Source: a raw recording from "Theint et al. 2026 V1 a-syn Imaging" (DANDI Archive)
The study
Lewy body dementias involve alpha-synuclein aggregates in cortical neurons and impaired visual perception. Thy1-jRGECO1a mice received alpha-synuclein pre-formed fibrils, which seed aggregates, or a control solution in primary visual cortex (V1), and were imaged awake through a cranial window over the following months.

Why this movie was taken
It is one of many recordings made to measure spontaneous and visually evoked activity; it was not chosen for its content and may be uneventful. This awake, head-fixed mouse is 5 months after injection; the file does not say which injection. Upper layers of V1, depth not given. Left: jRGECO1a fluorescence, a red calcium indicator that brightens when neurons and their processes fire; it does not report aggregates. Right: rise above baseline (dF/F, black 0% to white 60%) against each pixel's 30th percentile, smoothed; faint flickering grain is photon noise. By protocol, gratings in one of 8 directions drift for 1 s, then 3 s of gray; onsets and directions are not in the file. The 59.6 s excerpt has 150 frames, 0.4 s apart, each averaging four 10 Hz raw frames, which blurs fast events. Pixels 1.1 µm. Frames are rigidly aligned; depth motion and bleaching are uncorrected.

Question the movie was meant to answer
What activity, if any, do V1 neurons and their processes show while gratings are presented, and where and when?

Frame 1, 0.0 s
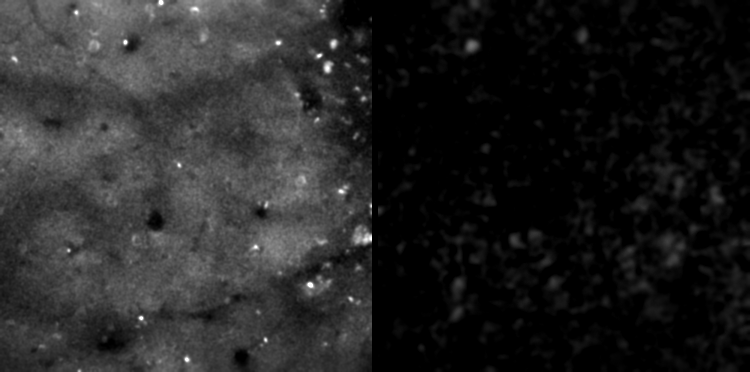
Here the upper layers of V1 are in a quiet state, with neurons close to their baseline calcium. Pyramidal neurons receive visual drive from the thalamus and from one another. When they spike, voltage-gated channels admit calcium, which binds jRGECO1a and brightens it for several hundred milliseconds, longer than the spikes themselves. In mouse V1, neurons preferring different directions are intermingled, so a grating typically recruits a scattered subset, while running and arousal can lift many cells together.

Most of the resting fluorescence comes from neuropil, the dense mesh of dendrites and axons, with only a few faint ring-shaped cell bodies whose nuclei hold less indicator. Blood vessels lack indicator and make the dark holes and bands. The compact bright points show little matching dF/F, so they are probably lysosomal indicator deposits or autofluorescent pigment rather than firing cells; nothing here identifies them as aggregates.

Activity is weak: a few soma-sized spots, one in the upper part of the field and several in the lower half, rise modestly above baseline, along with a hazy neuropil patch on one side. These may be low-rate firing or decaying earlier transients, and a single frame cannot tie them to a grating. The test now is whether cells or neuropil light up recurrently, near the 4 s stimulus cycle.

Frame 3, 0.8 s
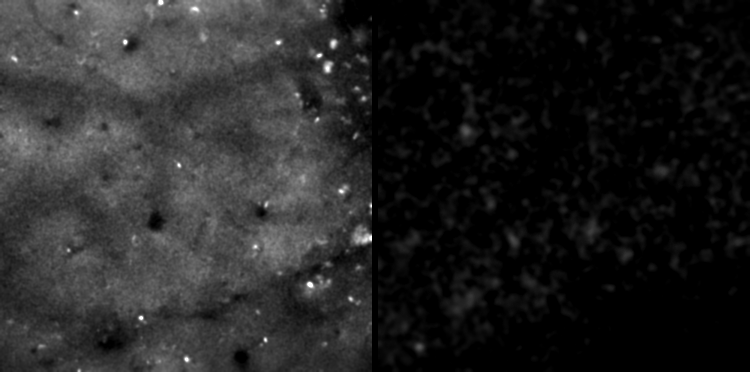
The V1 network stays quiet, and the few cells that stood above baseline have mostly settled back. The clearest one, a ring-shaped soma in the upper field, loses about half of its signal by 0.4 s and nearly all of it by 0.8 s, and its ring also dims in the raw fluorescence. Of the adjacent pair in the lower half, beside the central vessel, one fades and the other keeps its signal. This fits brief, low-rate firing that had ended, with calcium being pumped out and unbinding from jRGECO1a. The indicator is quick enough for this: in other Thy1-jRGECO1a mice, somatic signals in V1 halve in 110 to 180 ms (PMC6181368).

The neuropil in the lower half rises slightly at 0.4 s and then falls, most completely in the lower right corner. A drop shared by so broad an area could be a dip in common synaptic input or a little brain motion. The new faint spots are close to the noise, so no grating response is evident yet.

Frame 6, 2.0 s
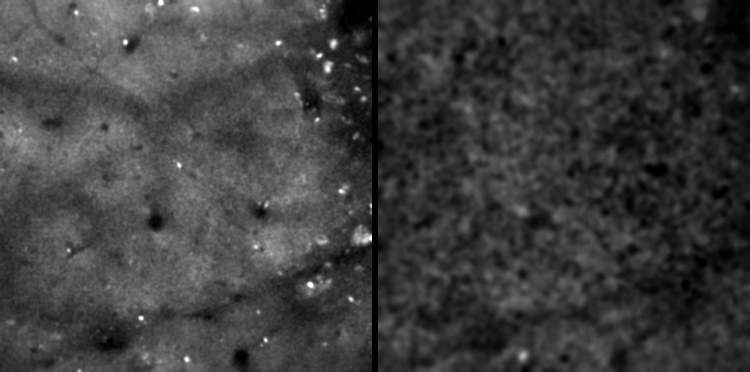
The V1 neuropil brightens almost everywhere at once, falls back and then brightens again more strongly. Its fluorescence rises about 10% at 1.2 s, is nearly back by 1.6 s and is up 10 to 17% at 2.0 s. Many axons and dendrites taking up calcium together, as in bursts of shared synaptic or arousal-related input, could produce this. The vessel lumens rise less, which argues against stray screen light, and the compact bright bodies scarcely follow, which argues against a change in excitation. A near-complete fall within 0.4 s is possible for calcium, since jRGECO1a signals in Thy1 mice halve in 110 to 180 ms (PMC6181368); depth motion may add to it.

One cell near the lower edge stands out: its small soma starts to brighten at 1.6 s and reaches about 30% above its surroundings at 2.0 s, probably a short spike burst. A smaller spot beside the central vessel persists from 1.2 s and is strongest at 2.0 s, so it may be an active cell or process, though a shifting vessel edge could mimic it. Two surges 0.8 s apart do not match the 4 s grating cycle, so a visual response remains unproven.

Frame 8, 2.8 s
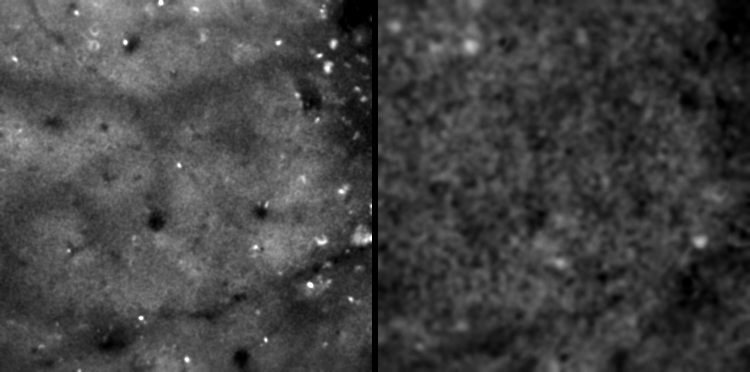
A few V1 cells now fire individually on top of a sustained rise in neuropil calcium. Two somata in the lower half brighten at 2.4 s and persist at 2.8 s, one by about 25% and one, just above the oblique vessel near the right edge, by about 35%. They gain on the surrounding neuropil for at least 0.8 s, as expected of calcium on jRGECO1a after spiking. The right-edge one has a bright crescent of cytoplasm around a darker centre, the form of a neuronal soma whose nucleus holds less indicator, and the large compact bodies next to it do not change. A cell that fires is therefore likelier than a deposit moving through focus.

At 2.8 s a group of ring-shaped somata brightens in the upper field, one of them strongly. Nearby cells may share input, though rings there also sharpen, so a small depth shift may contribute.

The neuropil dips only slightly at 2.4 s and is higher again at 2.8 s, so since 2.0 s it has held a plateau of roughly 10 to 19%. That looks more like a lasting shared input than the earlier flicker. The spot beside the central vessel has gone. No grating onset can be assigned from one such rise.

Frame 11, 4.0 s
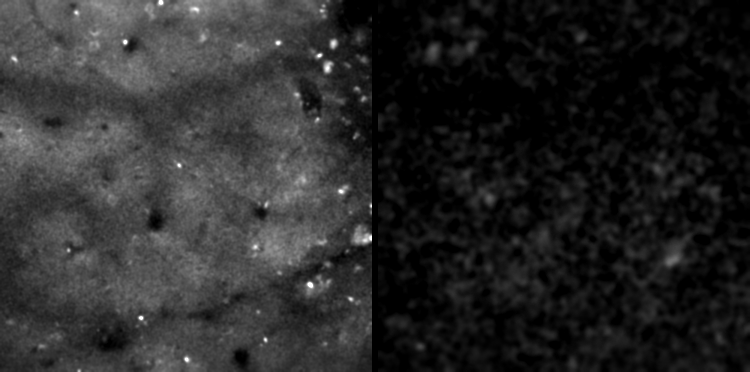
The V1 neuropil reaches the peak of its first sustained surge at about 3.2 s and then shuts down, as after a shared input of a second or so. On the right side it is highest, about 20%, and still raised at 3.6 s while the upper and central tissue already falls. Stronger synaptic drive to the dendrites and axons there could sustain such a patch, though tissue tilting through focus could also produce it.

By 4.0 s nearly the whole field has dropped to a few percent above baseline. Calcium can fall this quickly in Thy1-jRGECO1a neurons, whose somatic signals halve in 110 to 180 ms (PMC6181368), and the compact bright bodies show no matching drop, so lost input explains more than an excitation change would.

The cells have separate time courses. The right-edge soma fades to half by 3.2 s and is at baseline by 3.6 s, while two adjacent somata above the oblique vessel, at the lower edge of the bright patch, rise to about 20% at 3.6 s, and one stays up at 4.0 s. The upper somata remain raised from 3.2 to 4.0 s and so outlast the neuropil, consistent with sparse firing. One cycle is too little to assign a grating response.

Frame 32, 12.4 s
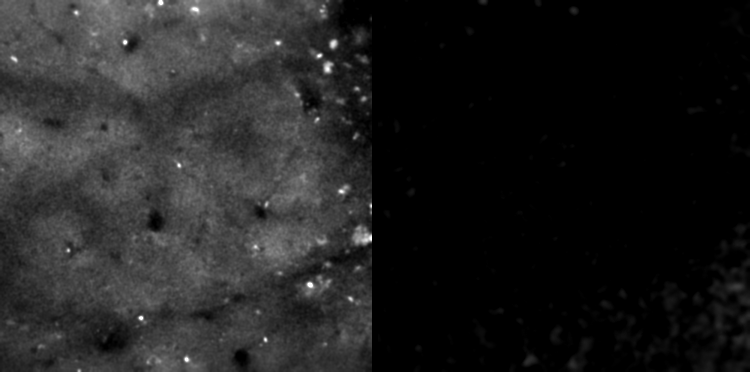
The V1 neuropil surges again at 6.8 and 7.6 s and more gently from 9.6 to 11.2 s, while separate sets of cells fire around it. Counting the peak at 3.2 s, the main crests now fall at 3.2, 7.6 and 11.2 s, close to the 4 s grating cycle. That is the first hint of visually driven synaptic input, although the extra surge at 6.8 s shows that ongoing activity is mixed in.

At 4.8 s, with the neuropil low, several somata stand out together: one against the lower rim of the central vessel at about 37%, the pair above the oblique vessel at 17 to 27%, and some upper rings. They peak as the shared signal wanes, as local firing would. Another set fires at other times. A soma in the upper left is raised at 8.4 to 8.8 s and again from 10.0 to 10.8 s, a lower-central soma from 8.4 to 9.2 s, and the crescent-shaped right-edge soma near 5.6, 8.4 and 10.8 s.

At 12.0 s the lower right corner is dark while the rest keeps a little signal, and at 12.4 s only that corner is raised. This tissue beyond the oblique vessel may receive different input, or the brain may be tilting through focus. Three cycles do not yet prove locking.

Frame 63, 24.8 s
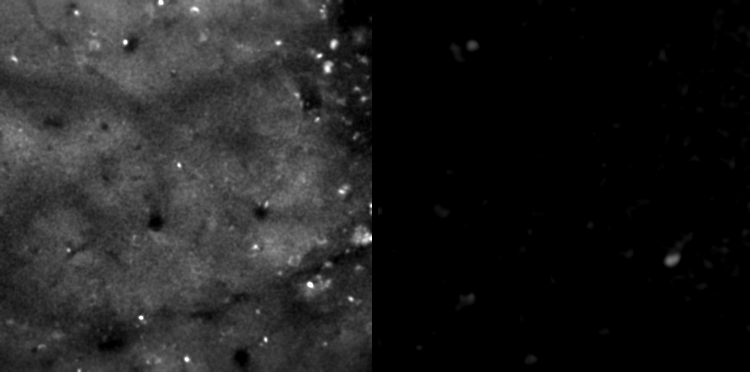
The V1 neuropil now crests near 15.2, 19.6 and 23.6 s, continuing the roughly 4 s rhythm begun at 3.2 s, so part of it is probably synaptic input driven by the gratings. In other mice, V1 neuropil follows drifting gratings more reliably than single cells do (PMC5519560). Extra surges at 16.4, 18.8 and 21.2 s point to ongoing activity as well. The crest at 23.6 s falls by 24.0 s, which is compatible with fast calcium clearance.

The strongest single-cell burst comes from a soma left of the oblique-vessel pair. It rises at 15.6 s, reaches about 50% at 16.4 s and decays by 17.2 s. It lies just below a compact bright body but is separate from it. The oblique-vessel pair, upper somata and left-central cells join it at 16.4 s. A similar group fires at 24.0 s, when one oblique-vessel soma reaches about 38% and stays raised to 24.8 s with upper rings, while neuropil falls to baseline.

Other cells are active between these groups: an upper-left soma at 14.0 to 14.4 s, a lower-edge soma at 21.2 to 22.0 s, and the right-edge soma at 14.0, 18.0 to 18.8 and 21.6 to 22.8 s. This last cell also recurs about every 4 s, but before the neuropil crests, so it has a different relation to the stimulus cycle.

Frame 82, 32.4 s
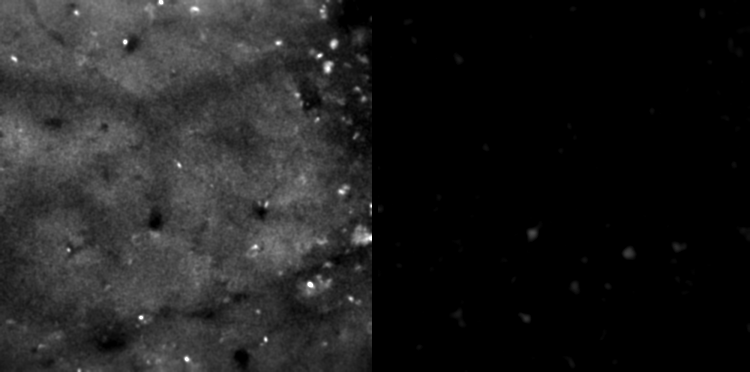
V1 cells fire in turn here while the neuropil gives two weak crests, near 26.8 and 31.6 s, roughly on the 4 s rhythm of the earlier ones. First, during 25.2 to 26.8 s, a lower-edge soma brightens (about 38% at 25.2 s), the right-edge soma follows, and a lower-central soma with an attached process peaks at about 46% at 26.8 s. At 27.2 to 27.6 s a left-central soma and a small lower cell replace them. The lower-edge soma is then raised again from 28.4 to 29.6 s, long enough to suggest repeated spiking, since a single jRGECO1a transient in these mice halves in under 0.2 s (PMC6181368).

With the second crest, the soma left of the oblique-vessel pair appears at 31.2 s, peaks at about 38% at 31.6 s and is still raised at 32.4 s. It sits beside a compact bright body rather than on it, so a firing cell is likelier than a deposit in shifting focus. The spot against the lower rim of the central vessel returns at 32.0 to 32.4 s. The vessel outline stays in place as the spot brightens, so it is probably a soma or process pressed against the vessel.

The neuropil falls below its usual level by 32.4 s. Lost shared input can do this, though depth motion may add to it. Different cells therefore take part from cycle to cycle, as expected if successive gratings or brain states recruit different subsets.

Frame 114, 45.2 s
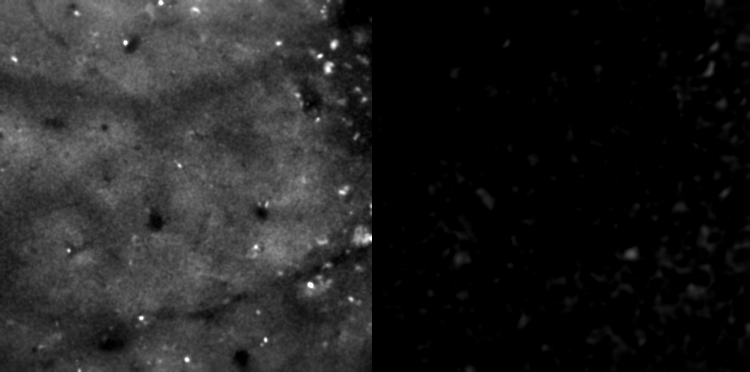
The V1 neuropil gives three clear surges, cresting at 34.8, 39.2 and 43.2 s, again about 4 s apart. This regularity, kept since 3.2 s, is hard to explain by chance motion and fits synaptic input driven by each grating. The first starts from the lowest level so far, at 34.0 s, and climbs about 20% in 0.8 s. The third is slower to fade, staying raised through 44.0 s, and the lower right again keeps signal longest.

Cells divide into those that lead these crests and those that trail them. The right-edge soma brightens from 37.2 to 38.8 s and from 42.0 to 43.2 s, fading around each crest, and a lower-central soma is raised at 36.8 to 37.6 s. After the 39.2 s crest, the oblique-vessel somata, the cell against the central vessel and the upper rings stay raised through 40.4 to 41.2 s while neuropil is at or below baseline. The oblique-vessel cell reaches about 37%, so these somata outlast the shared input. They are mostly quiet by 42.0 s.

The elongated patch at 41.2 to 41.6 s, fading by 42.8 s, follows the broad upper vessel's shadow. Slight vessel narrowing or displacement is likelier there than a line of firing neurons. The soma left of the oblique pair is raised again at 45.2 s, next to its compact bright body.

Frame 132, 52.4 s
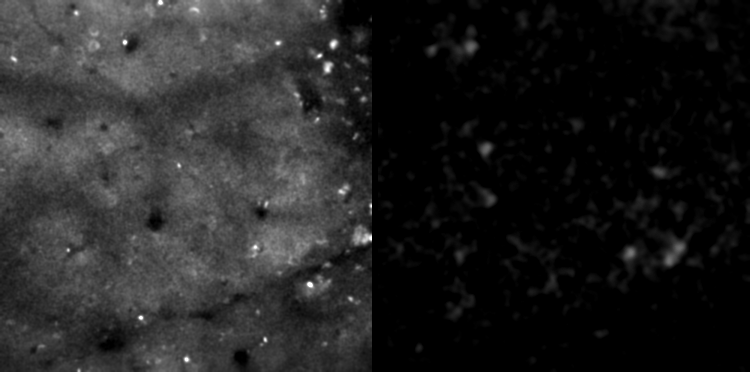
Several V1 cells now stand out together as the shared neuropil signal falls, the same order as after earlier crests. Neuropil holds a weak plateau from 46.0 to 48.0 s and rises again to 51.2 to 51.6 s, so the roughly 4 s rhythm continues at lower strength. A left-central soma brightens at 47.6 to 48.0 s and again from 51.2 to 52.8 s, peaking at about 37% at 52.0 s, after the neuropil has gone. This fits spiking that outlasts or follows the shared synaptic input.

Just above the oblique vessel, the two neighbouring ring-shaped somata are raised at 48.0 to 48.4 s, gone by 49.2 s, and raised together at 52.4 s, so the elongated signal is two cells. A 4 s return suits gratings. The cell left of them follows the same course, at 48.0 s and at 52.0 to 52.4 s; it lies beside a compact bright body but brightens separately from it. Another right-side cell recurs at 48.0–48.8, 50.8–51.6 and 52.4 s, and upper somata join at 48.0 and 52.0 to 52.4 s. Sharper rings there may add to their signal.

The right-edge soma does the opposite: it is raised at 46.0 to 46.8 s and weakly at 50.4 to 50.8 s, and is at baseline when the others fire. Opposite timing within the same field supports cell-specific activity, although the true grating onsets are unknown.

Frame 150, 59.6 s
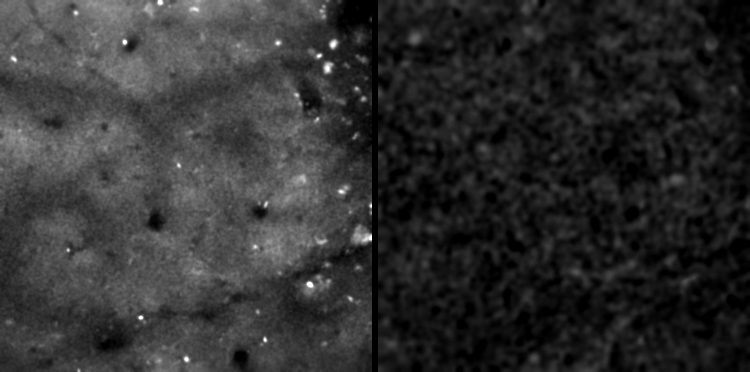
The right-edge neuron gives the interval's clearest transients. Its crescent-shaped soma is raised for almost 2 s from 53.2 to 54.8 s, absent at 56.8 s, bright by 57.2 s, strongest at 57.6 s (about 47%) and fading through 58.8 s, while the large bright bodies beside it stay constant. Each episode lasts much longer than one jRGECO1a transient in these mice (PMC6181368), so it probably reflects a train of spikes. A lower-central soma joins it at 53.2 to 54.0 s and at 58.0 to 58.4 s.

A second set fires between these episodes. The oblique-vessel soma is raised at 55.6 to 56.0 s, 4 s after its last rise, together with the cell against the central vessel (about 33% at 55.6 s), the soma left of the pair (38% at 56.0 s) and right-side cells. These follow the neuropil crest at 55.6 s. Neuropil crests again at 59.2 s, and one of the right-side cells is faintly raised at 59.6 s. The band along the upper vessel from 56.8 to 57.6 s probably reflects vessel movement or a calibre change.

Over the minute, the neuropil has crested on about the 4 s grating cycle, with one set of somata trailing the crests and another leading them. Visually driven activity is therefore likely, although onsets are needed to say which set responds to the grating itself.

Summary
V1 neurons receive visual, recurrent and arousal-related input, and spiking lets in calcium that binds jRGECO1a. Here a field-wide neuropil signal swells about every 4 s, with crests near 3.2, 7.6, 11.2, 15.2, 19.6, 23.6, 26.8, 31.6, 34.8, 39.2, 43.2, 46.4–47.2, 51.6, 55.6 and 59.2 s. On average it rises and falls by about 8%, with irregular surges in between.

Individual somata fire around these crests. Most, including those above the oblique vessel, in the upper field and left of centre, are brightest at or up to about 1 s after a crest (for example 16.4, 24.0, 40.4, 52.4 and 56.0 s). A few, led by a crescent-shaped soma near the right edge, brighten during the second or two before it. That soma was first taken for a deposit, but its ring form, its independence from the unchanging bright bodies beside it and its rhythm fit a neuron.

Falls within 0.4 s do not rule out calcium, since somatic signals in Thy1-jRGECO1a mice halve in 110 to 180 ms (PMC6181368). The bright bodies barely follow the neuropil, so excitation changes explain little. Some depth motion remains possible, for instance where the lower right corner changes opposite to the rest (12.4 s).

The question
Largely answered. Activity repeats at 4.0 s, the protocol's grating cycle. The mean cycle accounts for 38% of neuropil variance, against 6% expected by chance, and most of the 30 most variable sites share the period. Two other grating recordings, one from this mouse, show it too; two recordings in front of a black screen, one from this mouse, do not. Small sideways shifts of the tissue carry no such rhythm. Visually driven activity is therefore the best reading, with stimulus-locked depth motion not fully excluded. Because onsets are absent, it cannot be said which part of the cycle is grating and which gray. Direction tuning and any fibril effect cannot be judged.

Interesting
1. The right-edge soma brightens on nearly every cycle, by up to about 47% (18.4, 38.8, 57.6 s), and fades as most other cells rise. If the neuropil crest marks the grating, this neuron is active in gray and suppressed by the stimulus; if the grating comes earlier, it leads the response. High confidence in the rhythm, low in the cause. Aligning to onsets, with gray-only recordings, would decide.

2. Many somata stay raised for up to about 1 s after the neuropil has fallen, and the group changes between cycles. This could be recurrent firing, responses to grating offset, or different cells preferring different directions. Moderate confidence in the order, low in the cause. Sort trials by direction and compare longer gratings.

3. The shadow of the broad upper vessel also changes on the 4 s cycle and is darkest about 1 s after the neuropil crest. A dilating surface vessel, as in functional hyperaemia, would do this, but so would a small displacement. Low confidence. Label plasma and measure vessel diameter.

4. Compact bright bodies crowd the dark upper right margin. They could be lysosomal jRGECO1a, known in these lines (PMC6181368), pigment-laden macrophages or damaged tissue. Moderate confidence in the pattern, low in cause. Test with spectral imaging and histology for lysosomes, microglia and phosphorylated alpha-synuclein.

